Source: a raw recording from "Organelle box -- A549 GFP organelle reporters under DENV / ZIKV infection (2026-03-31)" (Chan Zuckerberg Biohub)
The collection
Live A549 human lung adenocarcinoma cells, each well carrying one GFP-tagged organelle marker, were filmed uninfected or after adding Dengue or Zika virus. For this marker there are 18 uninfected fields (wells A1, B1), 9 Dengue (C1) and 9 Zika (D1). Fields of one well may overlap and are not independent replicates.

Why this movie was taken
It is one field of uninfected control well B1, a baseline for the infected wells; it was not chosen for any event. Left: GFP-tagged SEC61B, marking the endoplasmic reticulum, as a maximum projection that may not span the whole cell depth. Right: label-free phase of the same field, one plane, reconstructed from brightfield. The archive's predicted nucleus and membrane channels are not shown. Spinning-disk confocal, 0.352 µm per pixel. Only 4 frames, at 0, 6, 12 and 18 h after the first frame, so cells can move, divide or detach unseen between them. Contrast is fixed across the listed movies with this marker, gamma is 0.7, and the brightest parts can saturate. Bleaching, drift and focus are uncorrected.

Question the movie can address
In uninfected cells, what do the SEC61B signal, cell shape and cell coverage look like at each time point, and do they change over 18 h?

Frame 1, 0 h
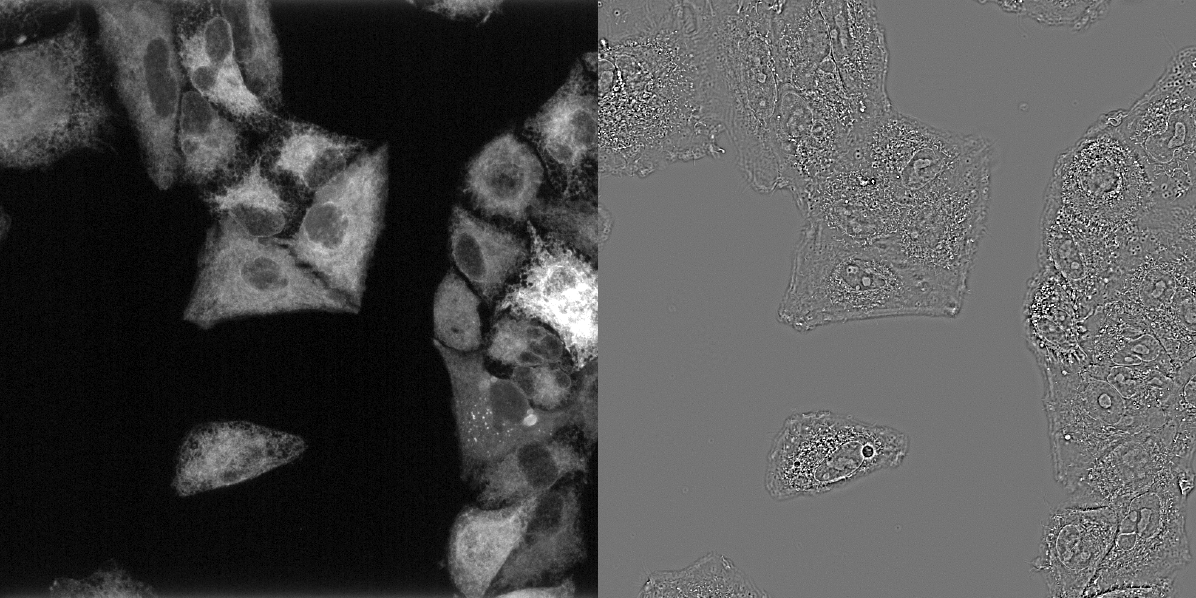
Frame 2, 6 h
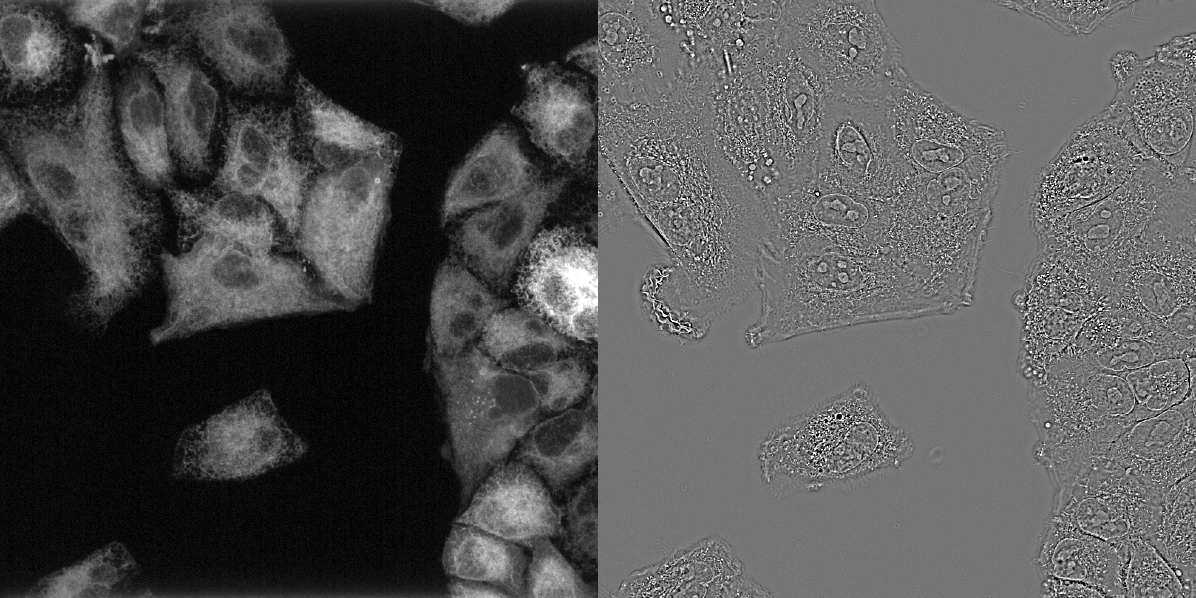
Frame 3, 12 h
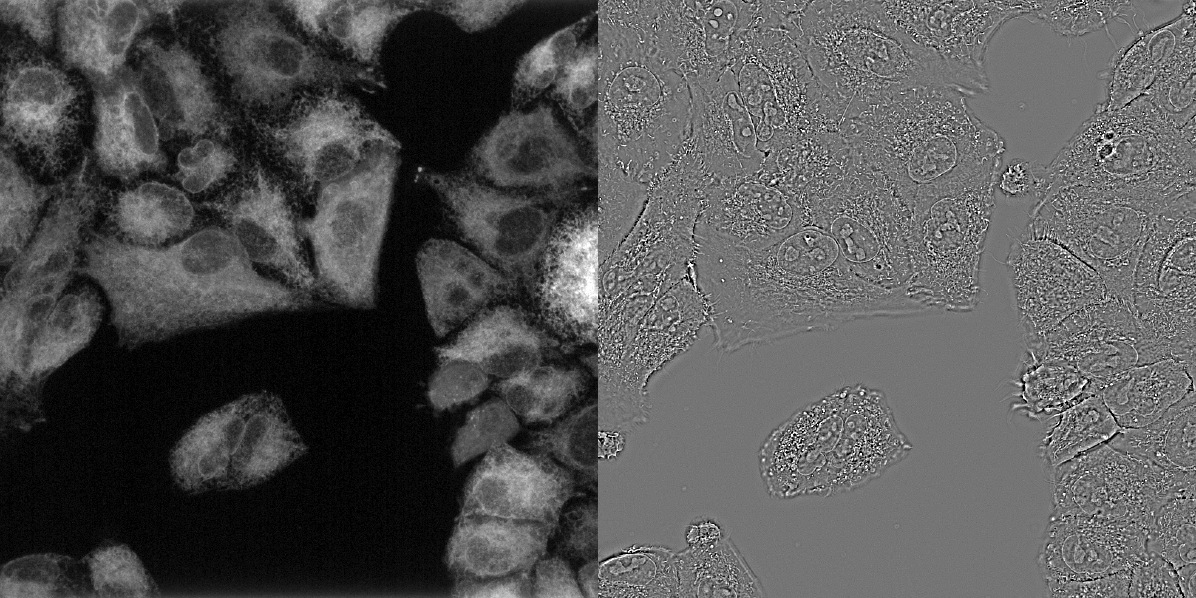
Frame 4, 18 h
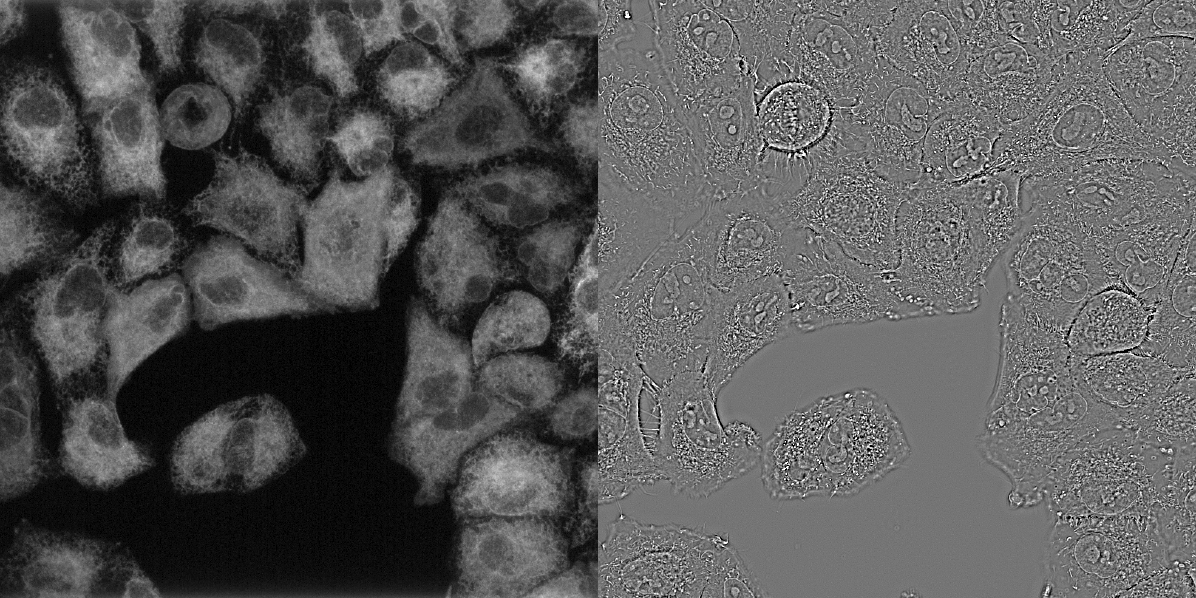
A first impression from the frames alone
A lone cell goes from one visible nucleus to at least two, inside one outline. The frames show one nuclear gap at 6 h. At 12 h there are two side-by-side profiles with an envelope line between them, and one profile is itself bilobed. At 18 h a central nuclear region lies between two dense ER masses, with a smaller profile in one of them. The footprint grows, but no second outline appears. Daughters normally separate within a few hours and this cell has free substrate all round, so a single outline 6 h later is worth explaining. Inference: failed cytokinesis, late abscission, overlapping daughters, or one deeply folded nucleus seen earlier from another angle.

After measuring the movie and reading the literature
A lone cell probably divided without moving apart
An isolated lung-cancer cell with one visible nucleus at 6 h contains at least two nuclei at 12 and 18 h inside one outline; gaps in its internal membranes suggest, without proving, two tightly pressed daughter cells filling the mother's old footprint rather than one cell that failed to split.

The decisive tests are missing: no membrane or midbody marker, z-stack or frames closer than 6 h were available, and no continuous border was found in phase. What follows concerns one object in one movie.

A solitary uninfected A549 cell shows one oval nucleus in phase at 0 and 6 h. At 12 h two nuclear profiles lie pressed together along one envelope line, the left one bilobed. At 18 h a central two-part profile lies between two ER masses, with a smaller one at lower left. The outline stays in place and grows from 852 to 1233 µm². Repeated frames, saturation and drift do not explain this. The observation is confirmed.

The ER appears divided. Bays poor in ER enter from opposite edges and point at the nuclear contact. An automatic score for such opposed bays is 0.36 and 0.42 at 12 and 18 h, deeper than all six single-nucleus views of isolated cells (0.55-0.90), including this object at 0 and 6 h. A binucleate-looking cell from the same well has no seam in 0 of 3 segments, whereas plain borders between cells do in 3 of 3. The evidence is imperfect: one of the four bay segments is shallow, thin margins can be dark, a known apposed pair was detected weakly, and no isolated binucleate cell was available to test the score.

A smooth outline does not prove a single cell. Two pairs in other uninfected fields look alike; one appears with a border 6 h later, with identity inferred, and the other was not resolved. The projection can hide a border or overlay two cells, but it is unlikely to create the extra nuclei, which phase also shows.

I infer a normal division between 6 and 12 h with daughters still tightly apposed (about 65%). Failed cytokinesis is the main rival (about 25%), since the central nucleus at 18 h lies across the gap. Late abscission cannot be told apart. Mitosis, the reason for staying together and the lobed nuclei are untested.

The nearest paper opened, PMC7614879, shows daughters respreading into their mother's footprint in MCF10A; it also reports that Ras activation weakens this, which is a point against in a KRAS-mutant line. Cytokinesis failure is equally known. The record says nothing on division. What is left is an example, not a new principle, so interest is low.

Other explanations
1. Failed or regressed cytokinesis: one binucleate or multilobed cell, about 25%. For: nuclei sharing an envelope line, compact outline, extra lobes, no continuous border, nucleus across the gap. Against: opposed ER-poor bays, absent in the measured binucleate-looking cell (n=1; a second candidate in uninfected1_7 at 6 h also shows no seam by eye, a check, without phase). The bay score was not tested on an isolated binucleate cell because none was found, and a new binucleate cell with two centrosomes could have two ER masses.
2. Late abscission: daughters still joined by a bridge, about 5%. Cannot be separated from the best explanation without a midbody marker.
3. One folded or rotated nucleus already there at 6 h, about 3%. Against: one phase contour at 0 and 6 h, then separate contours with nucleoli at 12 h; one phase plane leaves doubt.
4. Incoming cell or fusion, under 2%. Against: free substrate all round at 6 and 12 h, fixed footprint.
5. Artefact, under 1% for the nuclear change.

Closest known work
Nearest: PMC7614879 (opened). Control MCF10A daughters respread along retraction fibres into the mother's footprint and take its shape. Same: a pair filling the mother's outline. Differs: continuous films, another line, soon after anaphase; Ras activation reduced footprint matching, and A549 carries mutant KRAS (established knowledge), which if anything argues against. Left as new: only the example in A549 with an ER marker, apposed at two frames 6 h apart; no new principle.
PMC2893098 (opened): its discussion says daughters spread as their mother did. Differs: centriole study in HeLa, MCF10A, KP-7.7.
PMC5823655 (opened): abscission 2-3 h in normal adherent cells, delayed after suspension. Bears on the late-abscission rival.
PMC5438690 (opened): filmed cytokinesis failure makes binucleate cells in spheroids, about 20% above 2D. Bears on the failure rival; different cells, 3D.
PMC2669054 (abstract only): acytokinetic division gives multinucleate cells in myxofibrosarcoma lines.

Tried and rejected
Results against or weakening the reading:
- oriented-line filter on phase: no continuous border above granule texture;
- first 12 h bay shallow, 0.73;
- the ring scan finds low ER at thin margins at 6 h, down to 0.33, so depth alone is not specific;
- the segment ratio detects the apposed uninfected2_7 pair only weakly (0.74, 0.40, 0.54, 0.70);
- the opposite-bay score has only 6 single-nucleus views of 5 objects, two in infected wells, and no isolated binucleate cell. Bay positions and score were examined after seeing the images.
Failed: phase mask at 18 h merged the whole field. Similar ER halves (617 and 537 µm²) depend on a hand-drawn line, so they are not used as evidence. GFP total was not used to judge one or two cells. Main-field frame 4 also has a multinucleate-looking group near x 445-475, y 390-400, not analysed.
Could the image processing do it? GFP is a maximum projection that may miss depth: it can overlay two overlapping cells, hide a border or make nuclei seem to touch, so it could create the 'single outline' appearance. It is unlikely to create the extra nuclei, which are also in phase. Phase is a single plane and can miss a border or a nucleus. Six-hour spacing hides mitosis and any temporary separation.

